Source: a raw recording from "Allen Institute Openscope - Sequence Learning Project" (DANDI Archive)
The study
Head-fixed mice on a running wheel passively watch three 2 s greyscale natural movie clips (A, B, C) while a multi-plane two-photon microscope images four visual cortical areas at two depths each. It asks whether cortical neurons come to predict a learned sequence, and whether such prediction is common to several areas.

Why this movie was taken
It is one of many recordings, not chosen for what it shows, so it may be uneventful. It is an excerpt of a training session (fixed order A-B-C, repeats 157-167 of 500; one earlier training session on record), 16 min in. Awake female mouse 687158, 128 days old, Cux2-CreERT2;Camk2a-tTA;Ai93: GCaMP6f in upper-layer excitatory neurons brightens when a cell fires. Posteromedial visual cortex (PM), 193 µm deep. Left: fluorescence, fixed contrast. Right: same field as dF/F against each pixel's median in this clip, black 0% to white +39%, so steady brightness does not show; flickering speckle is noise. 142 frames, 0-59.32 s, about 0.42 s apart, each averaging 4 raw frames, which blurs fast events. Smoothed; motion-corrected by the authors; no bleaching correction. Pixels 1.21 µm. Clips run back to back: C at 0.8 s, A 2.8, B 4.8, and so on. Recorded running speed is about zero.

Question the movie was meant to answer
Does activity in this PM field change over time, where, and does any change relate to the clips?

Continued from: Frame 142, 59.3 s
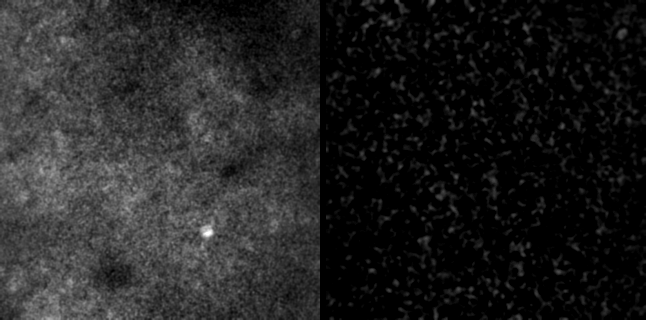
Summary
Excitatory upper-layer neurons in PM fire when visual and internal inputs sum above threshold; calcium then enters and GCaMP6f brightens, fading as the cell clears it. Throughout the minute this population fires sparsely. It is quiet at 0.0 s, then a few probable cell bodies take turns, each usually active for about a second or less. The busiest spell is about 6-12 s: the lower left neuron fires for most of a C clip (7.2-8.8 s), a left-side neuron bursts at A's onset (9.3 s), four other cells fire together at 9.7 s and subside by 10.1 s, and a B-period group follows at 11.4-12.6 s. After that, bursts are scattered, with near-silent spells (13.9 and 30.7 s). The left-side neuron fires again at the start of every later A, the last at 57.2 s, and also in the first few B clips. A right-of-centre neuron fires around the end of most A clips. By 59.3 s almost everything is silent. Activity is lower after the busy spell, without a steady trend.

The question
Largely answered for this excerpt. Activity clearly changes over time, mainly in scattered single cells, with only about 2% field-wide swings. Several cells keep a fixed relation to the clips. The left-side neuron, one cell by position, rises within about half a second of A's start in nine of ten A clips (9.3, 15.1, 21.0, 45.0 and 57.2 s among others) and is at its median in the last frame before each switch, so it looks visual rather than anticipatory. It is not exclusive to A: it fires about 0.6-0.9 s into the first four full B clips, then weakly or not at all. The right-of-centre neuron is clearly raised around the end of seven of ten A clips, often before B starts (16.4, 22.7, 34.5 and 58.5 s), and late in three C clips. A neighbour fires late in four B clips (such as 6.7 and 42.5 s). Shuffling the phase of each A-B-C cycle almost never reproduces these three patterns, though the cells were picked afterwards. Such tuning to brief passages is common: about 97% of AM-PM neurons were movie-tuned in another study (PMC10619982). The B group as a whole and the lower left neuron's C bias did not hold up. Anticipation is unresolved for the cells that fire before a switch, because in a fixed order closing frames and expectation coincide. One excerpt cannot show learning or compare areas.

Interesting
1. The left-side neuron starts after the switch to A, whereas the right-of-centre neuron starts before the switch to B. The second is the better candidate for anticipation, but late-A images explain it as simply. Fairly sure of the timing, unsure of the cause; test in random order, where A is not always followed by B.

2. Four separated cells, with neuropil near two of them, fired together at 9.7 s but never again as a group. One of them fired again about 1 s into A at 21.9 s and weakly at 40.4 s, so part of the event may be visual and the coincidence may reflect arousal or internal input. Moderately sure of the coincidence, unsure of the cause; test with trace correlations against shuffled data and with pupil size.

3. The lower left neuron sustained firing for over a second in two C clips, yet at other times fired late in A or stayed silent, with no consistent clip time. Its gain may depend on internal state, or something unrelated to the clips may drive it. Fairly sure of the variability, not of the cause; test across all 500 repeats, with pupil and eye tracking.

4. One compact object below and right of centre stays very bright without a clear dF/F signal. It could be an over-expressing or calcium-loaded, unhealthy cell, or autofluorescent material. Sure it is steady here, unsure what it is; test with a z-stack for a filled nucleus, a spectral check and re-imaging on later days.

